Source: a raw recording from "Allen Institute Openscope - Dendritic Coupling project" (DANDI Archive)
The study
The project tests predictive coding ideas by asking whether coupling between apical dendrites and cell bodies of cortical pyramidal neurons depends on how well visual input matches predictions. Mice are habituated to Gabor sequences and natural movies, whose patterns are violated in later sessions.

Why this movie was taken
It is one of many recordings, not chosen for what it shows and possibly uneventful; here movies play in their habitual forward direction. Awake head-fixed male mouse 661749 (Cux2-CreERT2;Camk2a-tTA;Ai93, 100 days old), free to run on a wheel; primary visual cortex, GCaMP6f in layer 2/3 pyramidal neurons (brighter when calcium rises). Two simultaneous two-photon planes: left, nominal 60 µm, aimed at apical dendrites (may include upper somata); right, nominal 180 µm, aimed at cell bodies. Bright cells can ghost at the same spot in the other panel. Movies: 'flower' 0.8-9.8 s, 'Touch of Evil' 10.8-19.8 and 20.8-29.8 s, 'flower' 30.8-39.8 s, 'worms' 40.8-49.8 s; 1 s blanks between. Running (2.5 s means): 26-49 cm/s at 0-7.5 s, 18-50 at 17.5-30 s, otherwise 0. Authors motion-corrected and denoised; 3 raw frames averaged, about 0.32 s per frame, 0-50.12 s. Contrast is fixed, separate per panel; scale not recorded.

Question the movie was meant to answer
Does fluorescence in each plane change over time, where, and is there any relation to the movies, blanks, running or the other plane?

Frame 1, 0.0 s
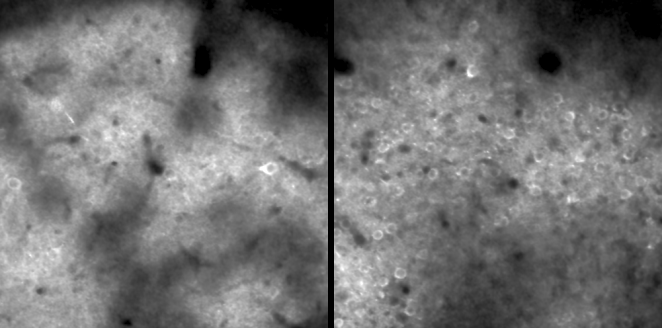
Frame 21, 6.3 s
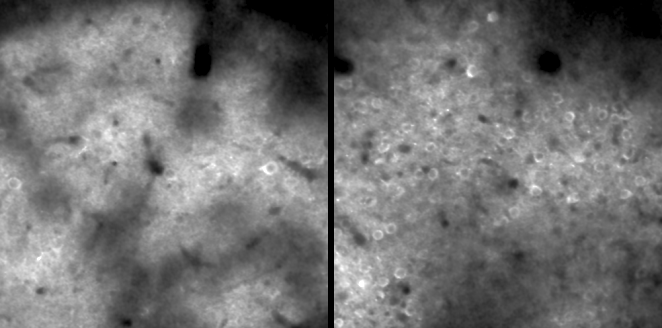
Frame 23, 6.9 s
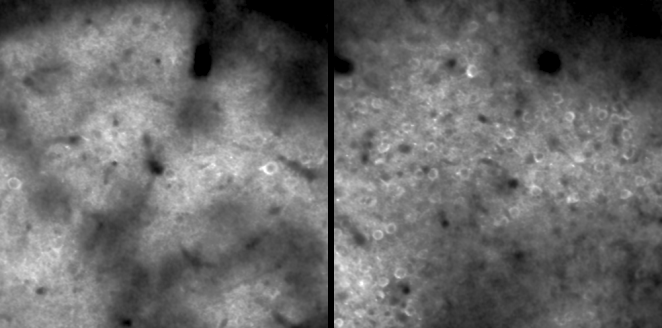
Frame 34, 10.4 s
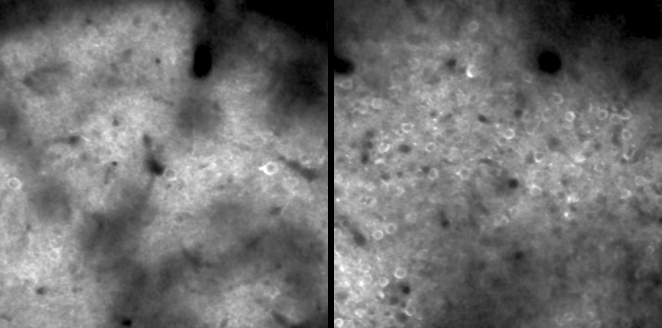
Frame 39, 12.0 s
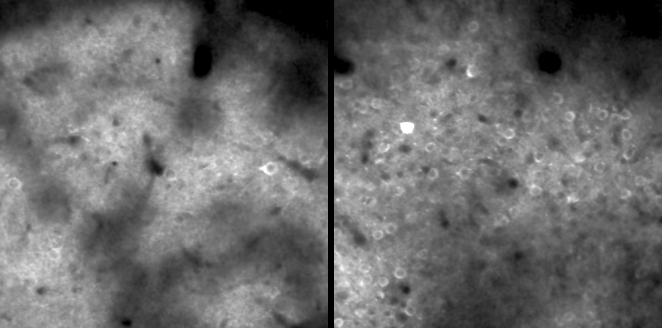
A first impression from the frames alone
One layer 2/3 soma fires in all six blanks and was not seen firing at other times. The frames show this soma brightening at about 0.6, 10.4, 20.5, 30.6, 40.7 and 50.1 s, around blanks after three different movies, with the mouse still or running. The start of each rise (30.6, 50.1 s) precedes any next-movie onset. In a sparse field where most cells fire once or twice, this regularity is hard to get by chance. Inference: the cell signals movie offset, the blank screen, or an expectation of the next movie in a habituated sequence. Fixed one-second blanks cannot separate these.

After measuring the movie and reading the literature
A visual cortex cell that fires between movies
One nerve cell in one mouse's visual cortex lit up in all six blank gaps around five film clips and not during the clips, and the cell at the matching spot 16 days later lit up only in blanks too, but in just three of six.

First, what is missing. Whether this cell signals movie offset, the blank itself or an expected next clip needs long grey screens, darkness or gaps of varied length. These clips have none, so the cause is untested. Eye movements are not available either.

What is seen is firm. One soma in the deep plane brightened in six of six blanks and in none of the five movies. Peaks are 12-25 noise units; the largest movie-time value is 1.6, and the six events are the same at three thresholds. The ring, plane median and bright patch nearby change little, though ring and left panel correlate weakly with it (0.47 and 0.55), as scatter or ghosting would. Searching ten phases of the cycle found this cell and its tail only. Averaging three raw frames and denoising blur timing by about 0.3 s but should not confine one soma to blanks (inference). The 50 s excerpt is the larger limit: six blanks of a long session.

The prediction tested on other days gave a mixed answer. At 116 days registration is good (r 0.72; best wrong shift 0.21), and the predicted spot fired three times, only in blanks, but in three of six. At 93 days registration is weaker (0.36 against 0.16) and the predicted mask fired three times in blanks and once mid-movie. Moving the mask about 4 px separates a blank-locked part from a neighbour, but I chose that after looking. So the strict count is nine of nine transients in two sessions of one mouse. Two usable movies of other mice had no such site.

The skipped blanks matter. Four fully sampled blanks failed, two in each other session, all with the mouse still and all after 'Touch of Evil'. Running blanks fired eight of eight and still ones four of eight, p 0.077; after flower or worms six of six, after 'Touch of Evil' three of seven, p 0.070. Neither is significant alone, and they are confounded. Running during movies did not fire the cell in the main or 116-day session.

My best inference, about 60%, is a delayed OFF or contrast-suppressed pyramidal cell. The crossing 0.3-0.9 s into the gap and peak near movie onset also suit expectation, about 20%.

The record reports nothing on this. The nearest paper opened, PMC10849505, describes L2/3 cells active about 300 ms into grey gaps, and others ramping through them even before training. What is left as new is one cell's silence through natural movies with the same preference at 16 days. It is a new case of a known kind; the full-session trace would decide what drives it.

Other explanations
1. Expectation of the next movie or a learned interval (about 20%). For: late rise peaking near movie onset. Against: skipped blanks have the same interval; a similar ramp existed before training in PMC10849505. Not excluded.
2. Response to the film that ended (about 10%, may combine). For: fired after flower/worms 6 of 6, after 'Touch of Evil' 3 of 7 testable. Against: p 0.070, confounded with running, post hoc.
3. Eye or pupil change at movie end (about 5%). No eye data here, so untested.
4. Chance in a sparse field (under 1% for the main movie). Uniform-phase estimate 5e-6 for six events before selection; the phase search and the predicted spot at 116 days reduce the selection concern.
5. Screen light, z-motion, crosstalk, denoising or averaging (under 3%). For: weak correlation with ring and left panel (0.47, 0.55). Against: one soma only, ring, plane and patch nearly steady.
6. Different cells in different sessions (inference: about 10% at 116 days, about 35% at 93 days). Would weaken persistence, not the main observation.

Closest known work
NEAREST: PMC10849505 (opened in passages): mouse V1 L2/3 two-photon. After 1 s grating sequences a subpopulation becomes active about 300 ms into 800 ms grey gaps and another ramps to the end of the gap; the ramp is present before training. Same: L2/3 cells active at a delayed time in a short grey gap. Left as new: one cell with no event during natural movies, and the same preference at the matching spot 16 days later.
PMC7591255 (opened in passages): suppressed-by-contrast neurons are 1-5% in earlier work, VIP cells a major V1 source; locomotion enhances low-contrast responses in L2/3 pyramidal and VIP cells. Differs: gratings; our cell is labelled in a pyramidal line.
PMC5030095 (opened in passages): excitatory V1 cells are more active with running on grey screen. Differs: no brief gap-locked cell in the passages read.
PMC10192216 (opened in passages): ROI-averaged transients at stimulus offset to grey. Differs: averages, not single cells over movies.
PMC8397750 (opened in passages): movie-driven episodes in V1 stable in time but unstable in gain over weeks. Differs: within movies; grey appears in the passages only as method.

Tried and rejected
Plane-wide light, z-motion, crosstalk and chance: judged unlikely.
My first version said 12 of 12 transients in three sessions begin in blanks. A check went against it: the predicted mask at 93 days has an event at 3.2 s (z 8.2). The claim is narrowed to 9 of 9 in two sessions.
I also gave p about 0.04 for running and 0.05 for film; those were one-sided hand sums. Two-sided values are 0.077 and 0.070. The smaller values in a check (0.013, 0.028) counted barely sampled last blanks and are dropped.
Claim that blanks always drive the cell: rejected.
A wider blank-only population: not shown. Sites with at least 3 blank-only events number 1 per same-mouse movie; with 2 events required, 2, 3 and 4 sites there, and 0-2 in other mice, which chance may explain.
A candidate in rec_15984904 active in 4 of 5 early-movie windows also fired at 2.8, 18.9 and 47 s.
A last search on movie offset was refused for quota, so the literature check is incomplete.

